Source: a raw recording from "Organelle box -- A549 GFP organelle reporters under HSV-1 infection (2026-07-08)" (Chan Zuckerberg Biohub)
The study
Live A549 human lung adenocarcinoma cells, each well carrying one GFP-tagged organelle marker, were left uninfected or given mCherry-tagged herpes simplex virus 1 (HSV-1) at MOI 3 and imaged on a spinning-disk confocal every 3 h.

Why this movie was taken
It is one of 32 infected fields (wells B4, C4) filmed with the peroxisome marker PEX3, alongside 18 uninfected fields (A4, D4); it was not chosen for what it shows and may be uneventful. Four panels of one field: top left, GFP-PEX3 (maximum projection, perhaps not the cells' whole depth); top right, label-free phase; bottom left, the virus's mCherry, which fills infected cells; bottom right, Hoechst (DNA). The last three are single planes. Seven frames at 0, 3, 6, 9, 12, 15 and 18 h after virus was added; 0.351 µm per pixel. Fluorescence is reduced in size, with gamma 0.7 and fixed contrast; bright parts can saturate. Bleaching, drift and focus are uncorrected. Cells can move, divide or detach unseen between frames.

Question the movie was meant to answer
Over 18 h after virus is added, do the peroxisome marker, cell shape, nuclei and viral mCherry signal change, and if so when and in which cells?

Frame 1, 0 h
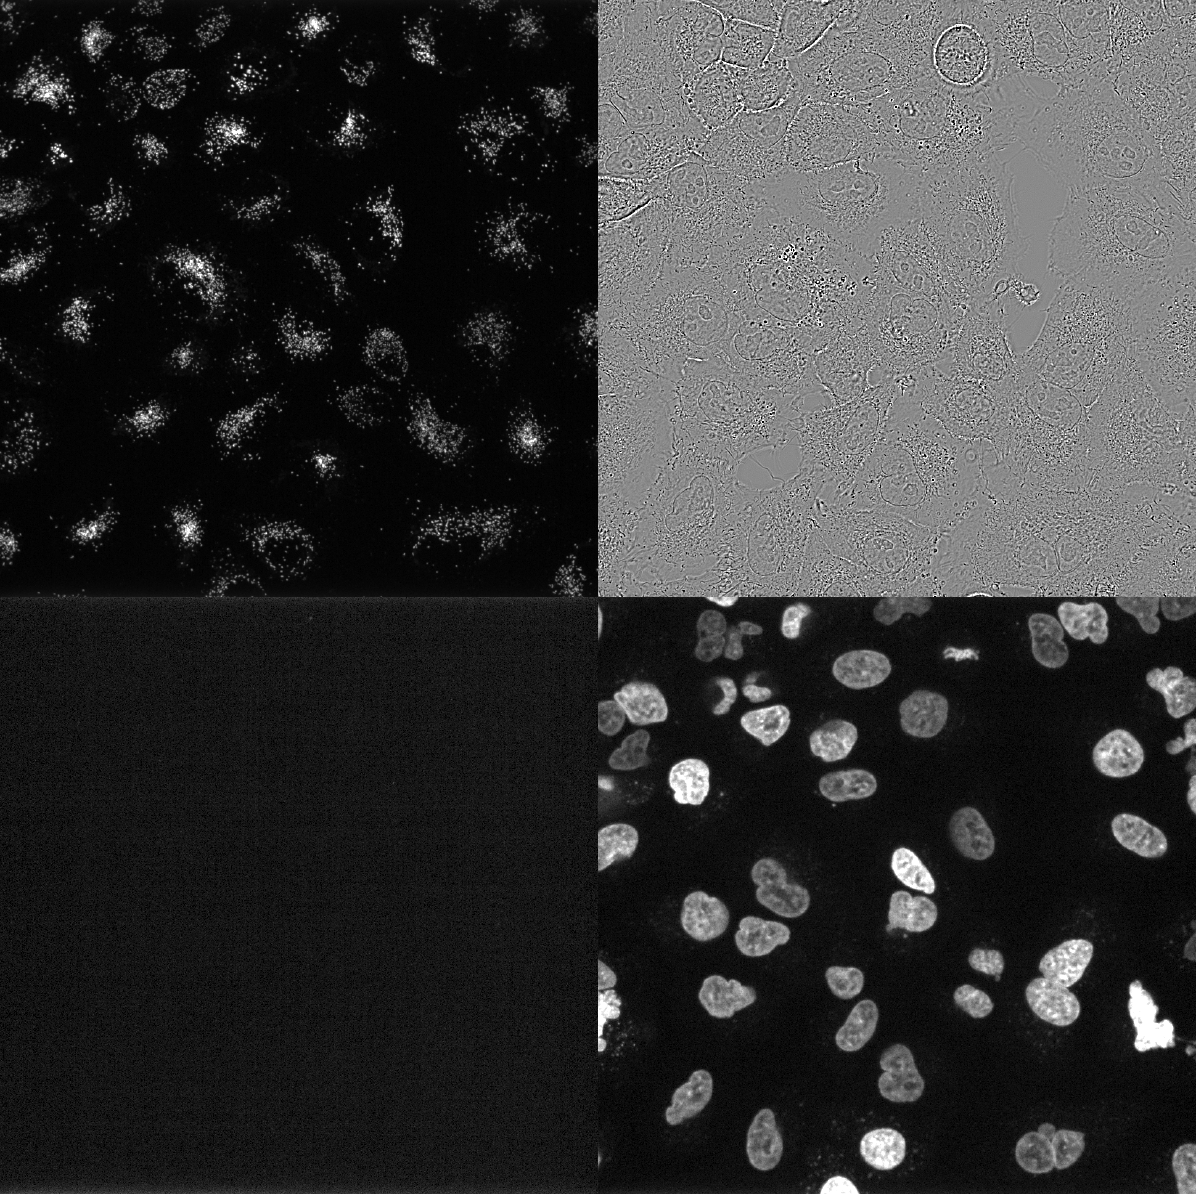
A549 cells are lung epithelial tumour cells whose peroxisomes oxidise very-long-chain fatty acids, handle hydrogen peroxide and start plasmalogen synthesis. PEX3 sits in the peroxisome membrane and docks PEX19, which delivers newly made membrane proteins, so GFP-PEX3 marks individual organelles. HSV-1 capsids travel along microtubules to the nucleus, where viral genes are expressed in a cascade and viral DNA is replicated. In other work, peroxisomes carry the antiviral adaptor MAVS, and HSV-1 increases peroxisome numbers, probably for envelope lipids. The experiment asks whether infection changes these organelles as the virus takes over the cell.

At 0 h the cells look like a healthy, uninfected monolayer. They are flat and spread, nearly touching apart from a few gaps, with visible nucleoli. Peroxisomes are separate puncta, mostly clustered beside the nucleus, and their number and brightness vary between cells before any viral effect. One rounded cell holds a compact metaphase plate, so the population is cycling. Many nuclei are lobed or crescent-shaped, a baseline irregularity to remember when judging later viral damage; a few very bright, clumped DNA masses may be dying cells. No cell shows mCherry above background, as expected before viral gene expression, so we cannot yet tell which cells have taken up virus.

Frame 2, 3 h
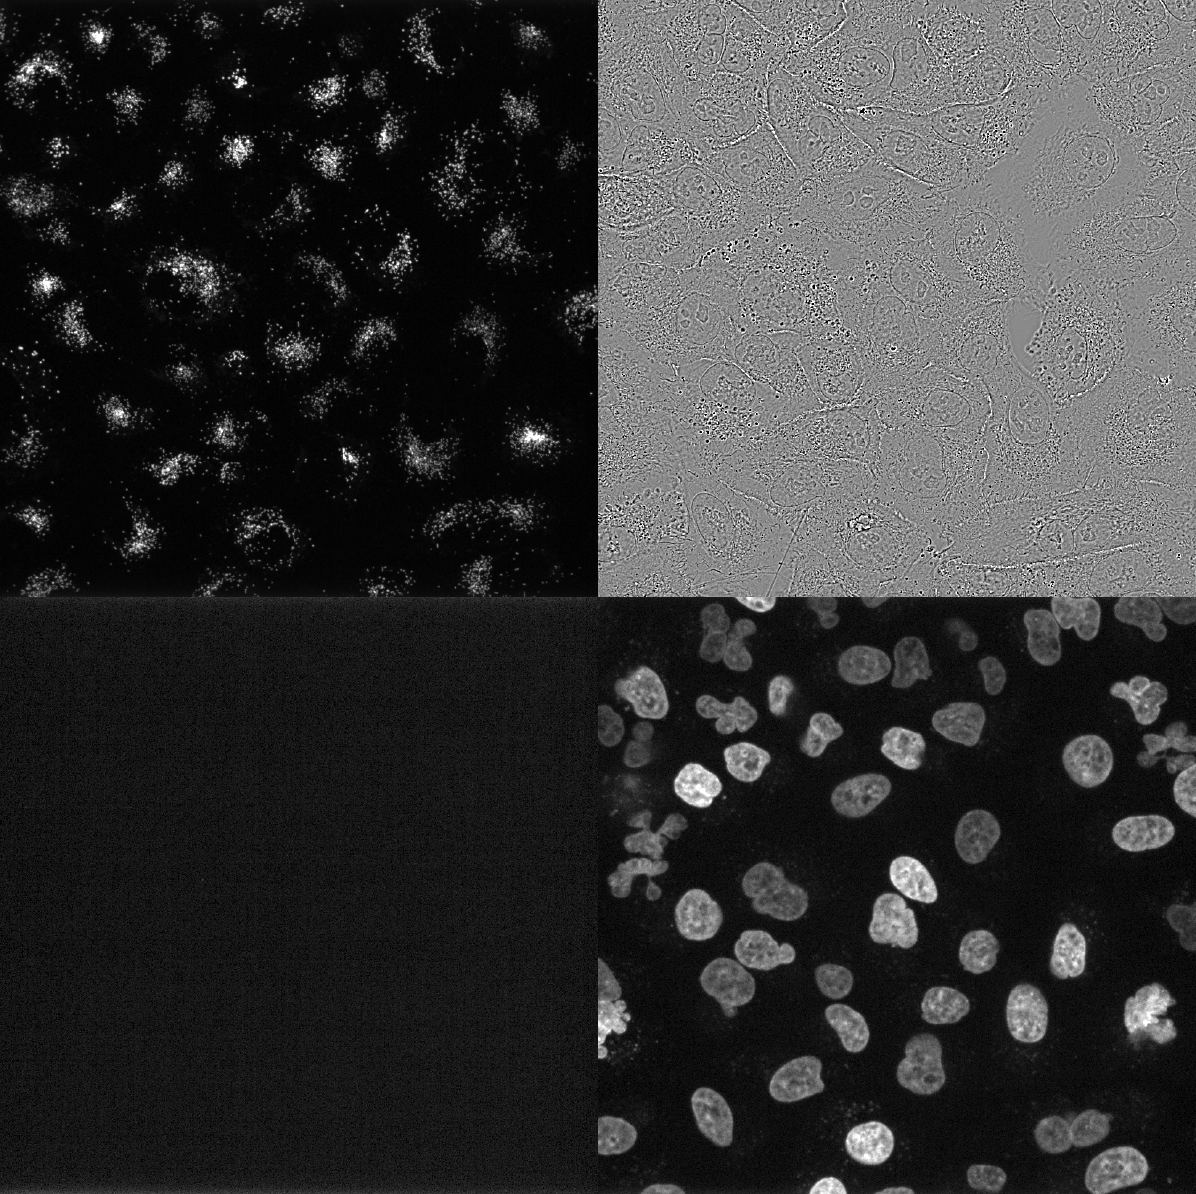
The monolayer is still behaving like a cycling, motile population, with no visible sign of viral takeover. The rounded metaphase cell and its plate are gone, and flat cells with interphase nuclei now occupy that area, so it has probably divided and its daughters have re-spread. A pair of small nuclei near the centre has enlarged and moved apart, as expected of recent sisters in early G1. Cells beside the bare strip on the right have spread thin lamellae across most of it, leaving one small opening.

The very bright DNA mass on the right is now dimmer, textured and lobed, within a spread cell that has abundant peroxisomes; this argues against my suggestion that it was dying. Several other nuclei are multilobed, but without a viral signal I would not attribute that to HSV-1.

GFP-PEX3 still marks separate, juxtanuclear puncta, with no consistent change. mCherry remains at background: in other work early viral genes are active by now, so reporter expression and fluorophore maturation probably lag behind.

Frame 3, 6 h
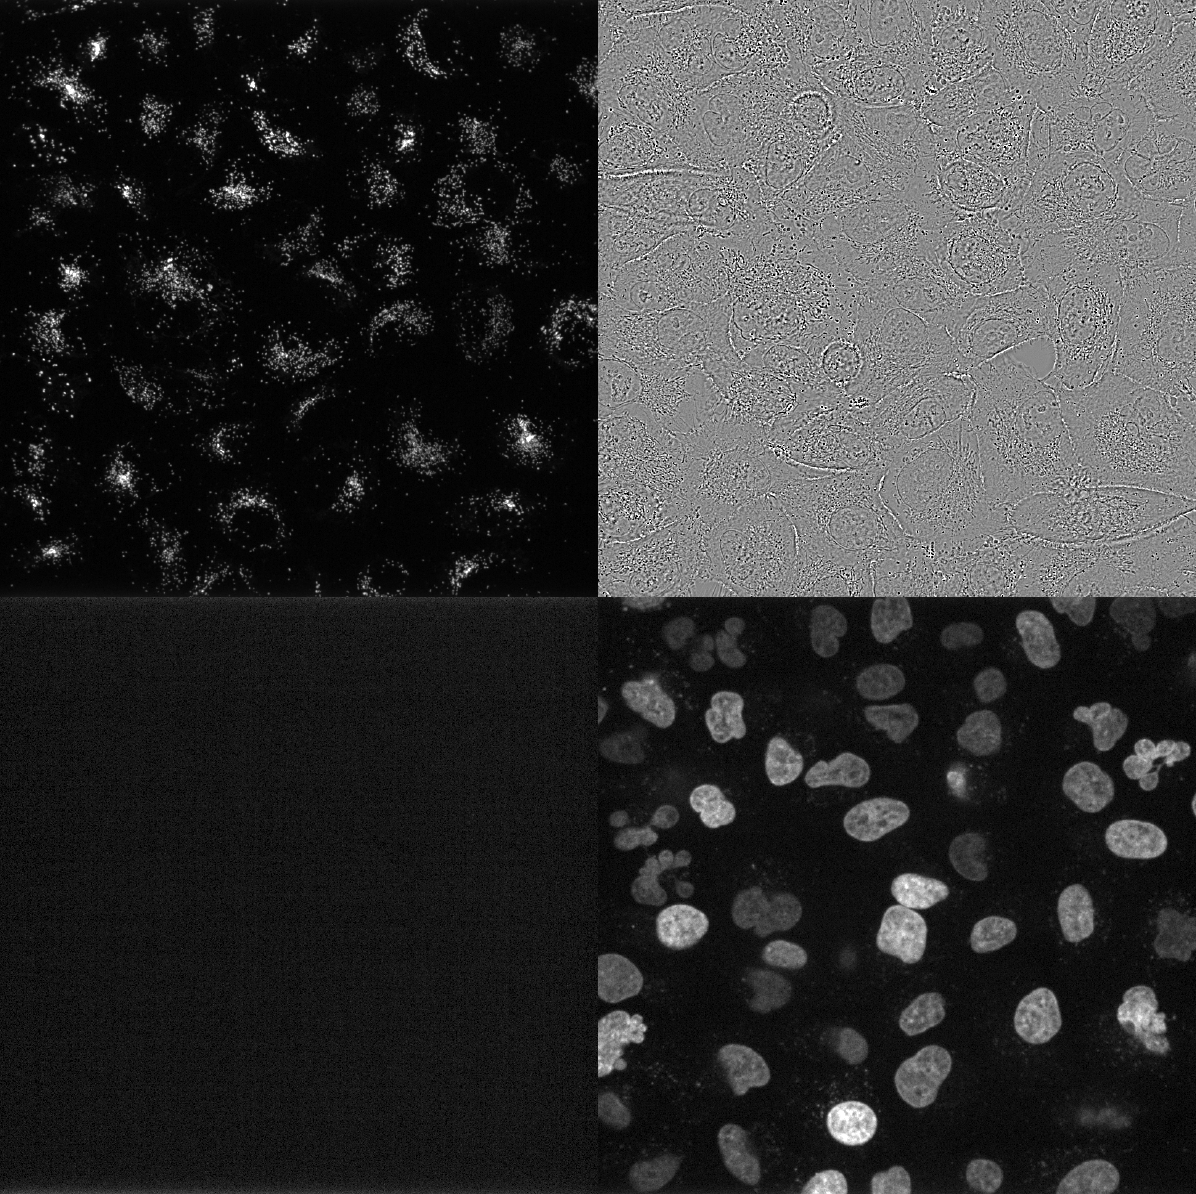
The monolayer is still moving and has almost closed its gaps, but some cells are now pulling in; this could be an early infection effect, though nothing yet proves it, and uninfected fields also hold rounded, thick-edged cells at this time, several of them dividing. On the right, the strip that cells had mostly covered by 3 h has thickened into continuous monolayer, and its last opening has become smaller still. Near the lower right, a cell with two touching nuclei has narrowed into a thick-edged spindle. Its nuclei have blurred out of the imaging plane, and its long peroxisome band has become a tighter cluster, as expected if it contracted and thickened. Two small, round, sharp-edged profiles have also appeared, with little in-plane DNA; they could be rounding or mitotic cells, or debris.

Other peroxisome pools look looser, with more scattered puncta, but bright clusters persist and no clear rise in number stands out. Most nuclei keep textured chromatin; several are dimmer, probably from focus.

mCherry remains at background in every cell, so the contraction cannot be tied to HSV-1. In other work, viral DNA replication is usually under way by this time, so the silent reporter does not exclude infection.

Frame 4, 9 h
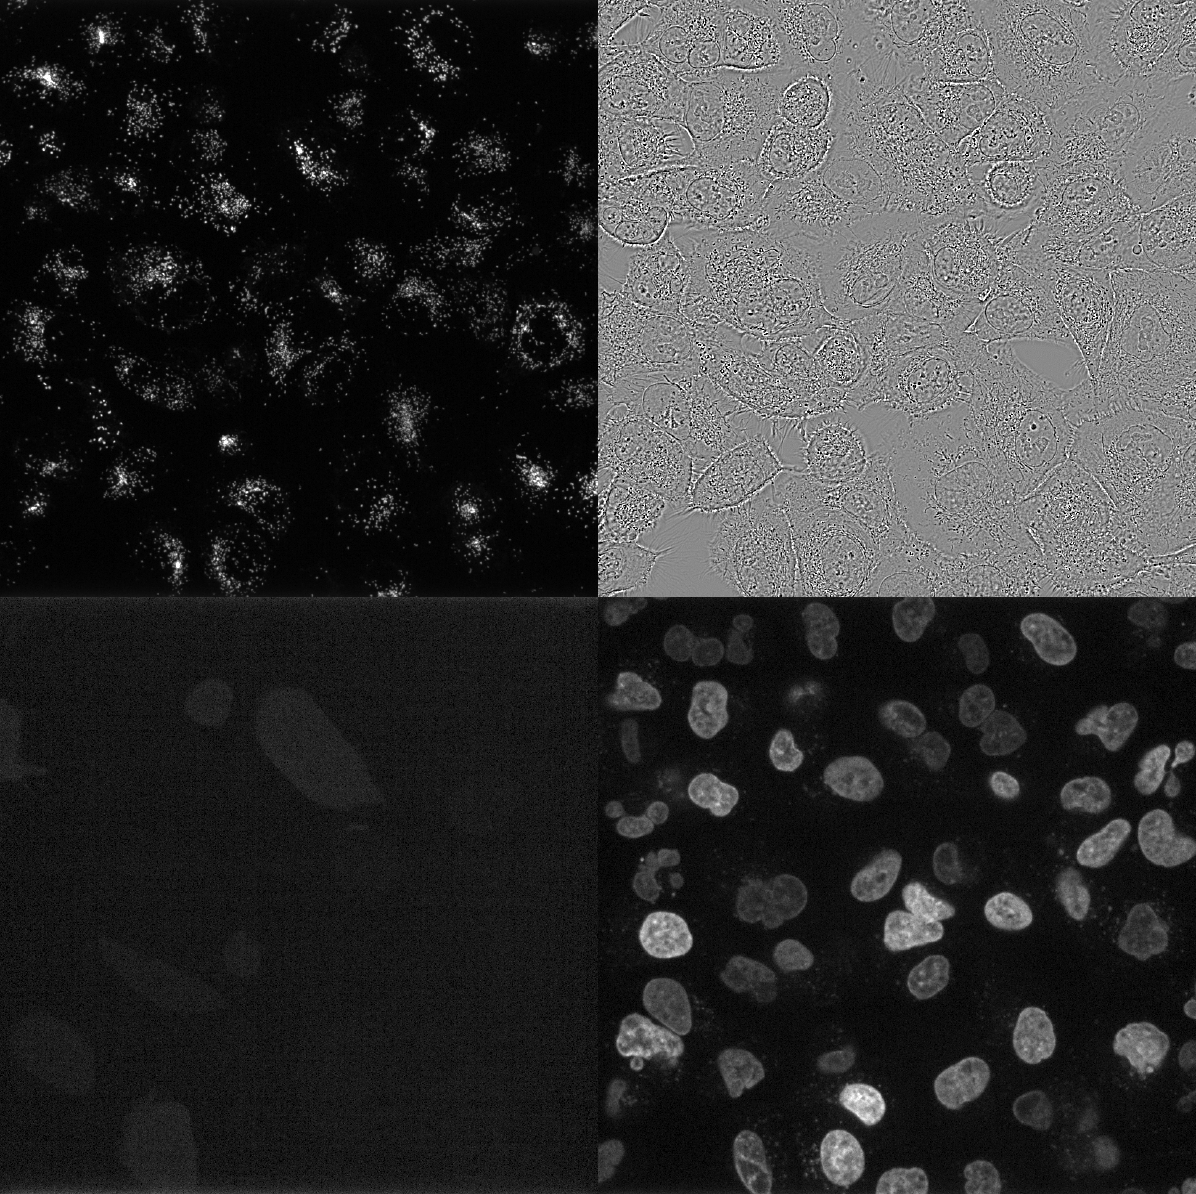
Viral gene expression has become visible: mCherry now fills about seven cells, faintly and unevenly, and is barely detectable in two more right of centre, while most of their neighbours remain at background. At MOI 3 most cells should receive virus, so the unevenness probably reflects differing genome numbers, onset times and reporter maturation; dark cells may still be infected.

Both small round profiles from 6 h are now mCherry-positive, so they are rounded infected cells, not debris. Other positive cells are still elongated or spread, so reporter expression does not require rounding.

The monolayer is also loosening: cells have drawn in, reopening gaps bordered by thin retraction fibres. Some thick-edged, contracted cells have no detectable mCherry. Uninfected fields keep closing their gaps at this time, so infection is the likelier cause of the loosening, although no single dark cell can be called infected.

Several nuclei, including one in the elongated positive cell, look hollower with brighter rims. Viral replication compartments could push chromatin outward, but focus could contribute. Peroxisomes remain punctate, clustered in some positive cells and sparse in others, with no consistent infection-linked change.

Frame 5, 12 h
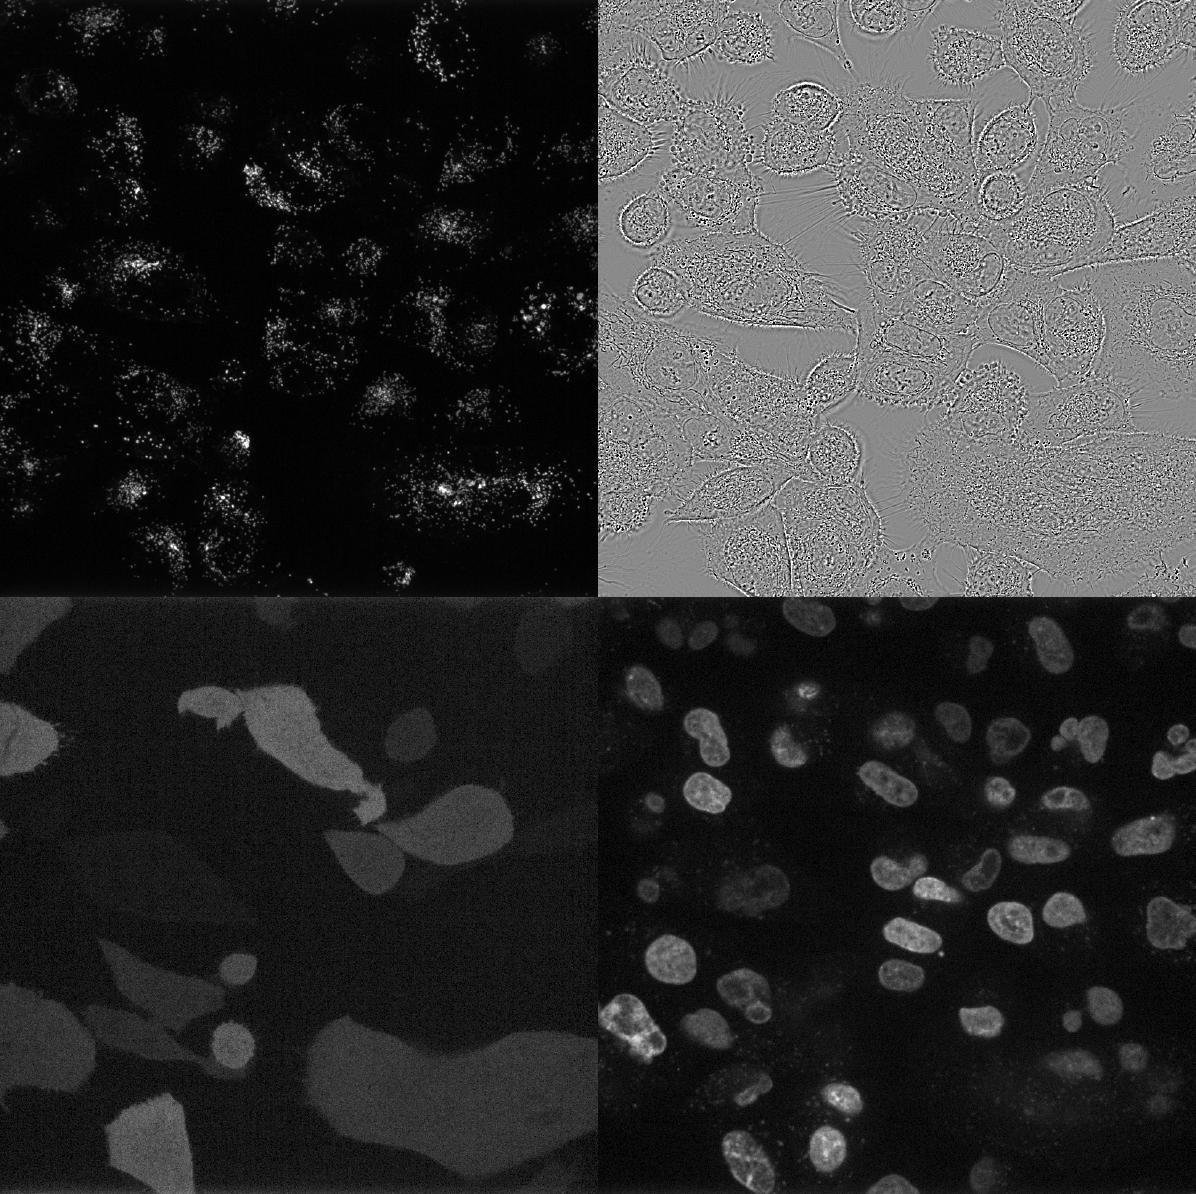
Infection is now remodelling the culture: mCherry has brightened in cells already positive at 9 h and appeared in many that were dark, taking the total from about seven clearly positive cells to about twenty. Staggered viral expression or reporter maturation explains this better than a second round of infection.

At the lower right, cells that were separate and essentially mCherry-dark at 9 h have been replaced by one giant, evenly mCherry-filled cell, over 100 µm long, with several dim nuclei and a long field of peroxisomes holding more than one bright cluster. Cell fusion is likely; HSV-1 glycoproteins gB, gD and gH/gL can drive it in other work (PMC10144430), but a large multinucleate cell spreading in is not excluded.

Elsewhere cells retract, leaving wide gaps and retraction fibres; some rounded cells remain mCherry-dark. Two positive cells right of centre, at most barely positive at 9 h, have hollow, bright-rimmed nuclei, strengthening the case for replication compartments displacing chromatin.

GFP-PEX3 across the field has dropped by nearly a third since 9 h, whereas uninfected fields hold steady, so bleaching alone does not explain it; protein loss or peroxisomes leaving the imaged depth could. Near the right edge, one mCherry-dark cell's peroxisomes became larger, brighter bodies, by swelling or clustering; no population-wide peroxisome increase is evident.

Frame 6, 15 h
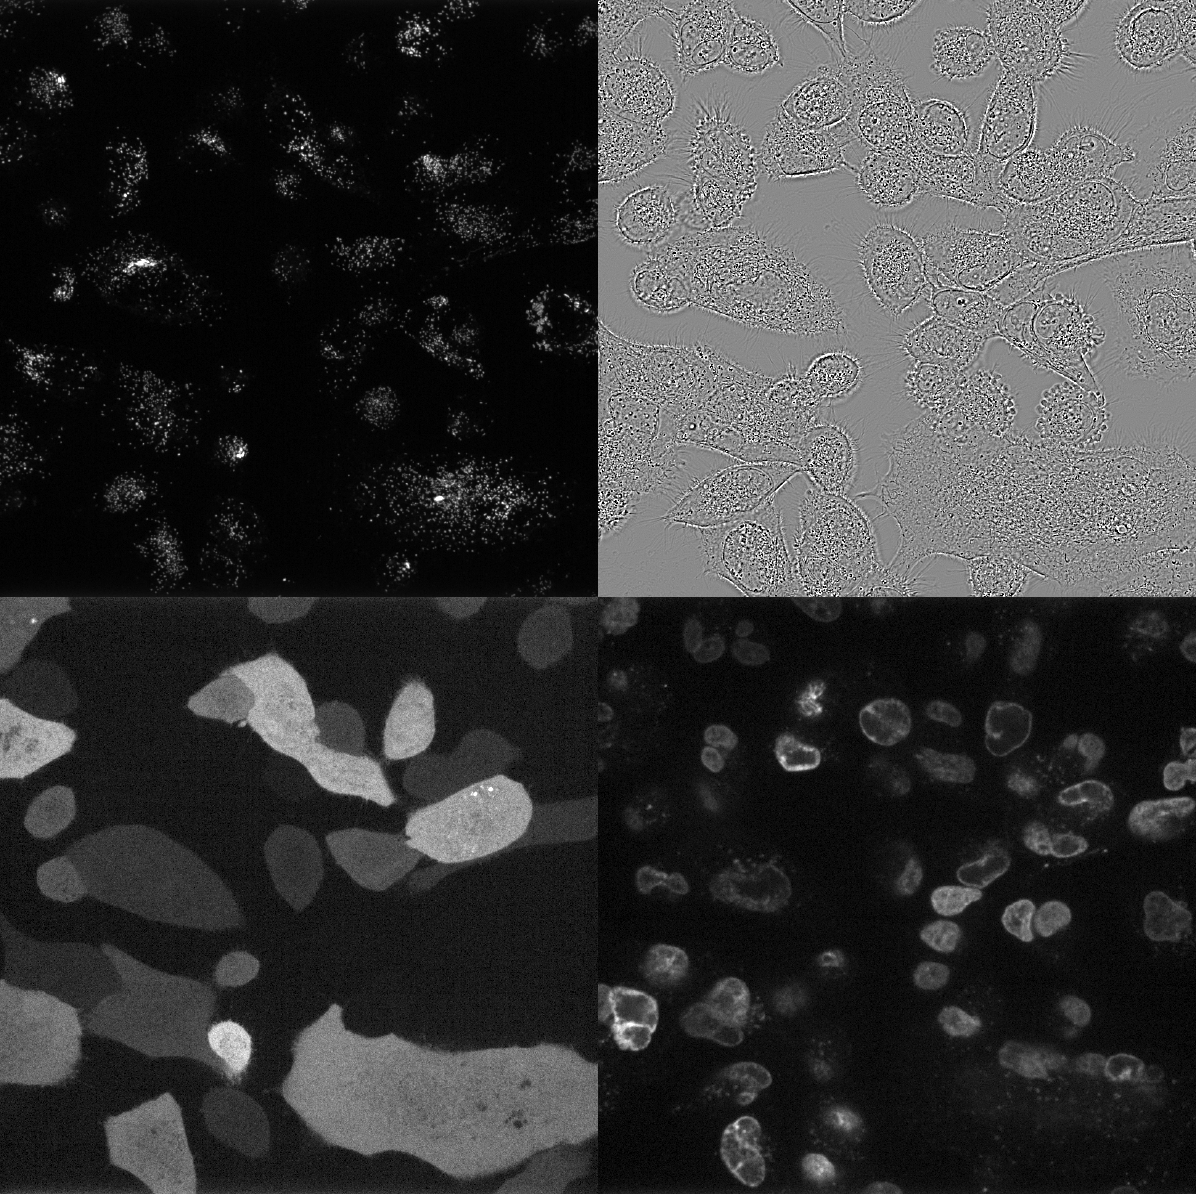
Infection has spread into overt expression across most of the monolayer: mCherry has risen sharply in the earlier positives, and many formerly dark cells now show it, though a group right of centre remains dark. Graded brightness still fits staggered expression.

More nuclei are now hollow with bright, uneven rims, including several in mCherry-positive cells. Uninfected nuclei of the same age stay evenly textured, so chromatin displaced by viral replication compartments is favoured over focus alone.

The giant cell has brightened evenly and gained dark, vacuole-like spaces. Its several peroxisome clusters have given way to scattered puncta around one intense focus, probably as pooled cytoplasm and microtubules reorganise. At the lower left, two positive cells that touched and were equally bright at 12 h now form one evenly filled territory with nuclei lying together, suggesting another fusion, though matched expression could also look even. Sharp intensity steps elsewhere show that contact alone does not mix cytoplasm.

In the large cell left of centre, peroxisomes tighten into a juxtanuclear band as mCherry rises. The dark right-edge cell keeps its enlarged bodies, now gathered into compact, striped masses up to about 4 µm across, so stacking, membrane overgrowth and swelling all remain possible. Retraction continues, widening the gaps.

